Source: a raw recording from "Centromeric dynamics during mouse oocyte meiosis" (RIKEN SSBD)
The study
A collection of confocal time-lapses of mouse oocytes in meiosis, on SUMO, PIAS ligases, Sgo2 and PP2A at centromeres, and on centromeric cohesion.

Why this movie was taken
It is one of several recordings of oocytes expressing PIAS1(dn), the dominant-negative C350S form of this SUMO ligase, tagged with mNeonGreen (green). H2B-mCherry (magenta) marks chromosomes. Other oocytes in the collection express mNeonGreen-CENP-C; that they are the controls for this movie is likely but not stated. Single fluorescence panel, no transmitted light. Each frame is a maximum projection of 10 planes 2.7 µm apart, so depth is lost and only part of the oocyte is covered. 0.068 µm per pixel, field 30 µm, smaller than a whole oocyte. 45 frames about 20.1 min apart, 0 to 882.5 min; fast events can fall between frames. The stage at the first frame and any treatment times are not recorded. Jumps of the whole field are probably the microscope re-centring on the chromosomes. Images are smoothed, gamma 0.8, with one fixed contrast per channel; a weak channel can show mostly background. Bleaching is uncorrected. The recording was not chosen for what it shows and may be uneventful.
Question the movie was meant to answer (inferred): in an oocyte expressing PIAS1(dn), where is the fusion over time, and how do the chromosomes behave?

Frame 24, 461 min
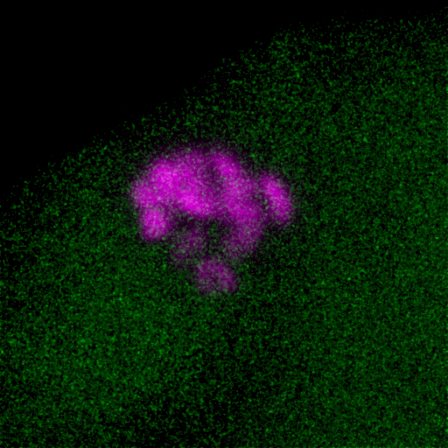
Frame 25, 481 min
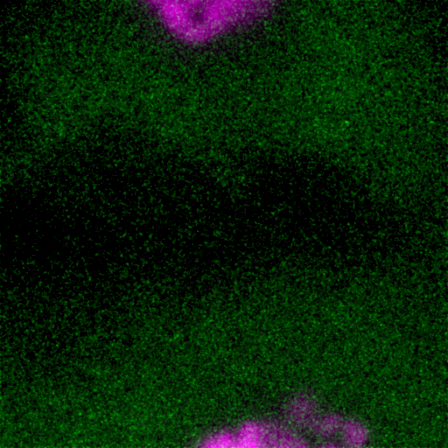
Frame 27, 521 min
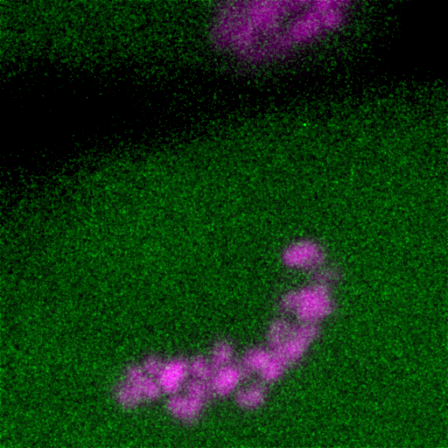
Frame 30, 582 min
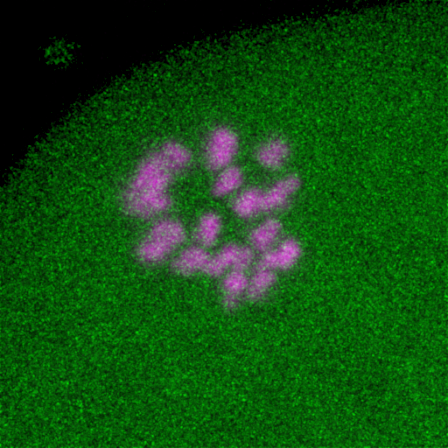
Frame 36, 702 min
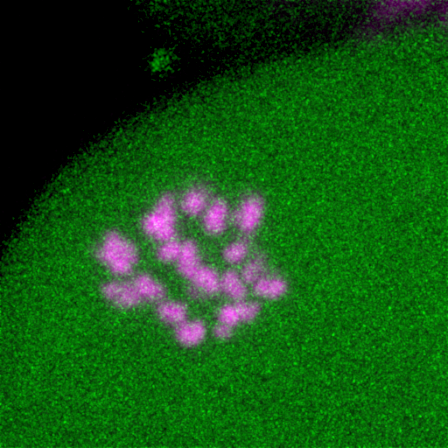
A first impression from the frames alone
PIAS1(dn) signal diverges between sister compartments after cytokinesis: the oocyte brightens while the polar body fades. Seen: at 481-501 min the haze beyond the cleft is about as bright as the oocyte's. By 602-742 min the polar-body region is close to background, while the oocyte is brighter than ever since nuclear breakdown. Both compartments inherit the same cytoplasm, so the polar body is an internal comparison, and an overall gain in detection cannot explain opposite trends. Inference: the oocyte keeps translating or stabilising the fusion after meiosis I, while the polar body stops making it, degrades it or leaks it. The polar body lying partly outside the 10 planes is the main alternative. The notes mention a weaker polar-body haze but do not use the divergence.

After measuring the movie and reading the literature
Egg brightens; its polar body does not
After a mouse egg cell pinches off its tiny sister cell, the polar body, a fluorescent protein made in the egg roughly doubles within a few hours while the polar body does not keep up (4 of 4 cells with this protein); whether the polar body truly loses protein, or only drifts partly out of focus, is unsettled.

A mouse oocyte divides very unequally, and both products begin with the same cytoplasm, so the first polar body is a natural comparison for the egg. The reader saw PIAS1(dn) fusion rise in the egg and fall in the polar body.

First, what speaks against it. The tests that would decide the cause (single planes, an inert co-injected protein, synthesis and degradation inhibitors) cannot be run. And the polar body's own chromosome red dims in 4 of 4 movies. Relative to that red, polar-body green does not fall in the main movie (0.234 to 0.235-0.256) or L29 (0.133 to 0.126), is inconsistent in L33, and falls only in L10. Maximum projection of ten planes, with the polar body at the field edge, could therefore have produced much of the fading. A general decline of the polar body would look the same. Near-black frames around 542-602 min are mostly edge effects, and a haze persists later.

What holds is the oocyte's gain. At fixed distance from the chromosomes, green rises in 4 of 4 oocytes, for example 0.098 to 0.318 in the main movie and 0.068 to 0.188 in L10, and the slope is steeper after anaphase I than 2-5 h before it in 4 of 4, weakest in L29. Projection is a poor explanation, because chromosome red does not step up with it and three distance rings agree.

The two compartments start near equal and separate in 4 of 4: the ratio goes from 0.80-1.12 to about 0.2-0.3 within about one to three hours, in 3 of 3 movies tested at matched distance from the cleft. About half of the split remains after dividing by chromosome red in 4 of 4, with one contrary frame in L29. So the polar body fails to share the oocyte's gain; whether it also loses inherited protein is open, with L10 the best case because transmitted light shows the polar body edge in focus.

The cause is inferred. Continued expression from injected message is simplest. It may not be about PIAS1: diffuse red also rises after division in CENP-C oocyte L2, but it stays flat in L18, so this is 1 of 2 controls. The claim is limited to these four PIAS1(dn) oocytes.

The nearest paper opened, PMC10654508, shows nascent translation bounded to the egg side of the midbody, and PMC9337984 notes that the first polar body soon degenerates. What is left as new is the live time course and its steepening after anaphase. The source paper was not found.

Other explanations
A. PB partly out of the 10 planes or field. FOR: PB chromosome red falls in 4 of 4, by an amount similar to PB green in main and L29; main f28-31 are edge-limited. AGAINST: L10 transmitted light and sharp PB chromosomes; matched-distance fall in 3 of 3 tested; about half of the split remains after red normalisation. As explanation of the PB fading: about 35%. As explanation of the whole divergence: about 10%, because it cannot raise the oocyte.

B. General PB decline (both fluorescent proteins lost or diluted in a degenerating PB). Fits both colours falling; cannot be told from A. About 35% for the fading.

C. Bleaching of a small, fully scanned PB without resupply. FOR: bleaching is uncorrected, both colours fall. AGAINST: L33 PB green falls 0.188 to 0.078 in three frames (0.153 to 0.040 at matched distance), steep for bleaching, though the PB also moves to the field edge in those frames. About 15% for the fading.

D. Whole-field gain: opposite trends in the same frames, one fixed contrast per movie. Under 3%.

E. PIAS1(dn)-specific regulation at meiosis I exit. No specific evidence; H2B-mCherry haze also rises in L2. About 12%.

F. Spindle exclusion or changed field making the oocyte look brighter after anaphase. AGAINST: same rise in three rings at fixed distance, 4 of 4. Under 5%.

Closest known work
Nearest: PMC10654508 (opened, passages read). In mouse oocytes a midbody cap bounds nascent translation on the egg side, and nascent protein leaks into the PB when the cap is disrupted. Same: new protein favours the egg. Differs: fixed HPG labelling at the midbody, not bulk cytoplasm of a live fusion over hours.

PMC9337984 (opened, passages read): states, citing others, that mouse PB1 degenerates soon after extrusion. Same: PB1 decline expected. Differs: no PB1 protein time course.

PMC5658433 (opened, passages read): injected reporters accumulate during maturation according to 3'UTR. Same: message-driven accumulation. Differs: no PB comparison or post-anaphase acceleration in the passages read.

PMC5703878 and PMC4049815 (not opened, search abstracts only): PIAS1 ubiquitin-dependent regulation in other cells.

Left as new: a live two-compartment time course in 4 oocytes, with the oocyte's gain steepening after anaphase I.

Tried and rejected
- My own first reading, a real PB fall at about 65%: lowered after PB chromosome red was used as a focus proxy, which removes the fall in 2 of 4 and leaves it unclear in 1.
- Whole-frame percentiles as oocyte trace: contaminated by empty field; replaced by plateau, then fixed-distance rings.
- PB boxes at main f28-31 and f38, L29 f27 and f29-30: edge-limited, not used for size.
- Red haze as inert normaliser: in L10 bleed-through explains it.
- CENP-C as split control: green too dim. L18 red haze is near-equal in its two halves (0.026 vs 0.023), which goes against a universal split, but offset and its unusually large division make it uninformative.
- PB chromosome sharpness as a focus test in main: similar to the oocyte's (0.08-0.10 vs 0.07-0.08) though the views look blurred and red is dim; treated as inconclusive.
- Tests needed but impossible here: single-plane stacks, inert co-injected protein, cycloheximide or MG132, bleaching control.

